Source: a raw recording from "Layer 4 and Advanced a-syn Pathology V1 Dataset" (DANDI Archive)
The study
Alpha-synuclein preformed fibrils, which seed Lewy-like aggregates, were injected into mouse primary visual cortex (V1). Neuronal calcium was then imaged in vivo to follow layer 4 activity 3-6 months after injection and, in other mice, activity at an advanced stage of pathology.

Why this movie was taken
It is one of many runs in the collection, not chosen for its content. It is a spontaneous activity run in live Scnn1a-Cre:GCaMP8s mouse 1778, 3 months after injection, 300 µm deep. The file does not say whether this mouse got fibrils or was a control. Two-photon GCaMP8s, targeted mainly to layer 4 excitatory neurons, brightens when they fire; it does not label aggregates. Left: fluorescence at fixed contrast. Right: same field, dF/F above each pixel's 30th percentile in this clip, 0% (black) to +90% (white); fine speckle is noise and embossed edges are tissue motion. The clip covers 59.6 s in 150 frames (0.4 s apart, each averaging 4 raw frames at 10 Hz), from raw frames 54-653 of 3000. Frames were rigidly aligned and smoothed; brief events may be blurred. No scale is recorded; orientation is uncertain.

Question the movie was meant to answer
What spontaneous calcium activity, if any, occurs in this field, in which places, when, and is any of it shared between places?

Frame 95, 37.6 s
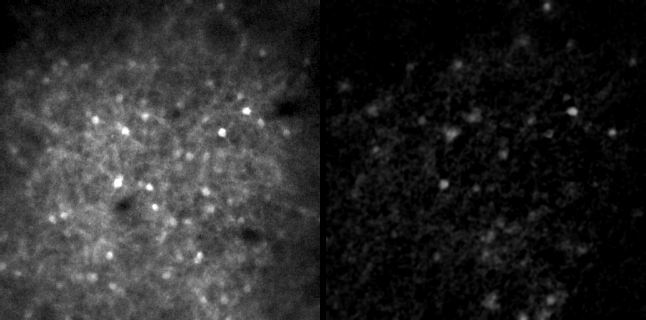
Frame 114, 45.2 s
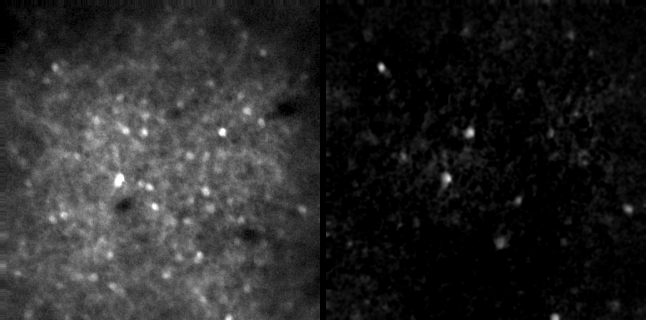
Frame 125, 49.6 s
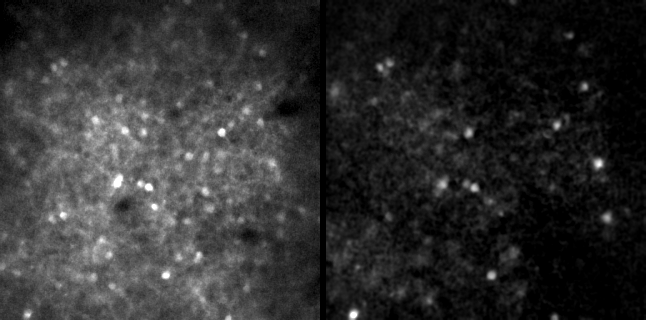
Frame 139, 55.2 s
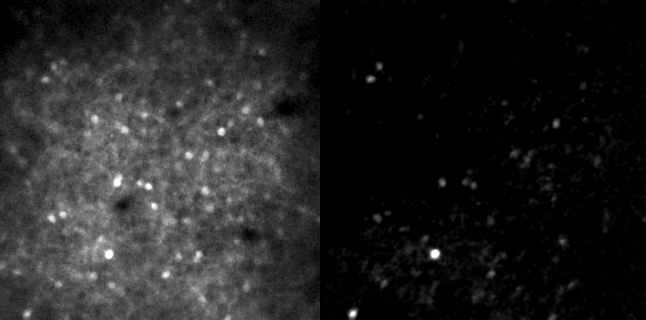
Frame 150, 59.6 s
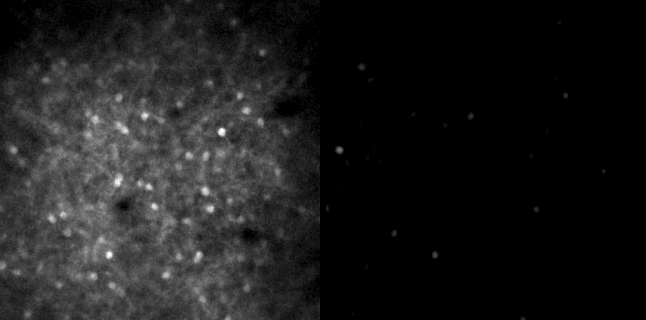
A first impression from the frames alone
Activity seems to extend stepwise along a line of cells or processes over about two seconds. Seen: the pair is bright at 49.2 s, a faint spot next in line is clearer at 49.6 s, and by 50.8 s both that link and a larger end structure are visible. The end structure is still bright at 52.4 s, while the intermediate link has become diffuse. The notes mention only a diffuse patch. Inference: this could be sequential recruitment of connected neurons, or a process linked to an active cell. The apparent spread is much slower than monosynaptic transmission or an ordinary back-propagating spike, so polysynaptic recruitment, slow dendritic calcium signalling or unrelated neighbours are all possible. Sideways displacement is a serious alternative.

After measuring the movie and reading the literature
Two overlapping bursts, not a stepwise spread
A row of spots in mouse visual cortex seems to light up one after another, but near, middle and far spots all begin a first, weak rise within about a second, and about two seconds later the middle and far spots jump in the same 0.4 s frame, so this single event is better described as two overlapping bursts than as activity travelling along a line.

What cannot be tested comes first: the order within 0.4 s, the true time course of the brighter pair cell (clipped in both panels) and the cells' shapes. Everything below rests on one event in one clip.

A layer 4 neuron that fires in bursts keeps its calcium indicator bright for a second or more, so neighbours bursting at different moments can look like a signal moving between them. The first reader saw such a progression from a bright pair, through a faint link, to an end structure.

The structures are real. The end rises from 23% to 57% dF/F between frames 127 and 128 (50.8 s), against noise of about 2.4% and a maximum of 18% outside frames 115-140. The field jumps sideways one frame earlier, but the rise survives motion correction and regression, and the static template changes little.

The order is not stepwise. PairA, bead and link begin at frames 121-122 and the end's weak first rise at about 120. At frame 128 bead, link and end jump together; link and end then share a time course (r = 0.93), while pairA does not step. The kymograph shows two blocks and no front. Two measurements go against this: the link's half-maximum falls at 122 or 127 depending on the measure, and its step at 128 is modest (z about 2.6). Still, a link already on at frame 122 cannot have been recruited between 49.2 and 49.6 s.

Which cells these are is inference. One out-of-focus cell with a process is possible, but the space between bead and end is nearly empty in the first burst and bridged only in the second, so several sources may overlap. Axial blur is a recognised cause of such mixing (PMC5823956).

Recruitment of the end by the pair is not supported. None of 6 earlier pair onsets was followed by an end event, and 40% of the clip lies within 1-8 frames after a pair onset, so one coincidence is unremarkable. Ordered triples do not exceed shuffle in 5 of 5 movies by a strict test that finds planted chains, although a looser test showed a slight excess in three. The same cells could not be found in two other movies of this mouse.

Processing could have contributed: averaging 4 raw frames makes events up to 0.4 s apart look simultaneous, smoothing can bridge bead and end, the ceiling hides pairB, and the 60 s excerpt limits recurrence.

No source paper was found. The nearest opened work, on spontaneous V1 ensembles and sequences (PMC8376248), leaves nothing new here. No link to synuclein can be made, since the mouse's treatment is unstated.

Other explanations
Mechanism of the pair-to-end lag (separate from the two-burst description):
1. Unrelated neighbours: about 55%. For: 0 of 6 earlier pair onsets (frames 12, 30, 37, 43, 66, 88) were followed by an end event (3-20 units, mean 14.0, random windows 11.3 with 95th percentile 31.9; this event 85-101); 40% of the clip lies 1-8 frames after some pair onset, so one coincidence is expected easily; neighbour following matches shuffle here (31 against 28.1, p = 0.30). Against: shared first rise of pair, bead, link and end.
2. Shared input or one cell's compartments, a weak burst seen near and a stronger one seen far: about 25%. For: shared first rise. Against: pairA has no step at 128; no morphology.
3. Polysynaptic recruitment of the end by the pair: about 10%. For: pairB rises 1-2 frames before 128. Against: 0 of 6 recurrences; link not intermediate.
4. Slow dendritic calcium wave: about 4%. For: a beaded process is visible, and the link's half-maximum is late on one measure. Against: no moving front in the kymograph; end's weak rise is not last.
5. Lateral shift about 2%, axial shift about 4%; no z reference exists.

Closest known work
Nearest opened: PMC8376248 (passages): spontaneous ensembles in mouse layer 2/3 visual cortex by two-photon imaging, with temporal sequences (seqNMF supplement) persisting across days. Same: spontaneous co-activity in mouse V1. Differs: layer 2/3, sequences over many cells across sessions; here one unrepeated event. What is left as new: nothing that one event can establish.
PMC6974354 (passages): V1 layer 5 soma and dendrite signals are strongly coupled, and some somatic events attenuate with distance; an ordinary route for rival 2. Differs: layer 5, known morphology.
PMC8643497 (passages): striatal fibril seeding raises spontaneous activity in S1 layer 2/3 and correlations during whisking, not stationary epochs. Differs: no spatial spread of events; treatment of mouse 1778 unknown.
PMC5823956 (passages): axial blur mixes neighbouring somata and neurites into one region.
PMC3689151 (abstract only): repeating sequences in hippocampal slice; repetition is absent here.

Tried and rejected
Lateral motion and a focus jump as main causes: not supported. Recurrence after 6 earlier pair onsets: none for the end; the bead's following changes (mean 23.1) match random windows (21.6), including the largest, 42 after frame 88 (95th percentile 48.3). Withdrawn from my first version: that the burst sits in a busy period of the whole field (a check compared with a one-frame dip at 119), and that half-maximum alone fixes the link's onset.
A first chain test with low threshold and same-frame steps allowed gave p = 0.05, 0.01, 0.05 in three movies, which goes against my reading. A stricter test (each step 1-6 frames later, z > 6) gave 2, 0, 6, 0, 0 chains against null 0.8, 1.1, 4.8, 0.4, 0.1 in five movies (p = 0.20, 1.00, 0.36, 1.00, 1.00) and found planted chains (22 against 3.0 with 15 planted). That the loose excess came from extended objects and weak onsets is my inference. The strict test does not score the reported event as a triple, and planted chains were bright. Other results, uncorrected: excess neighbour following in the 4-month movie (113 against 91.9, p = 0.01), excess synchrony there (48 against 30.4, p = 0.02) and in mouse 1101 (32 against 11.3, p < 0.002); not pursued.

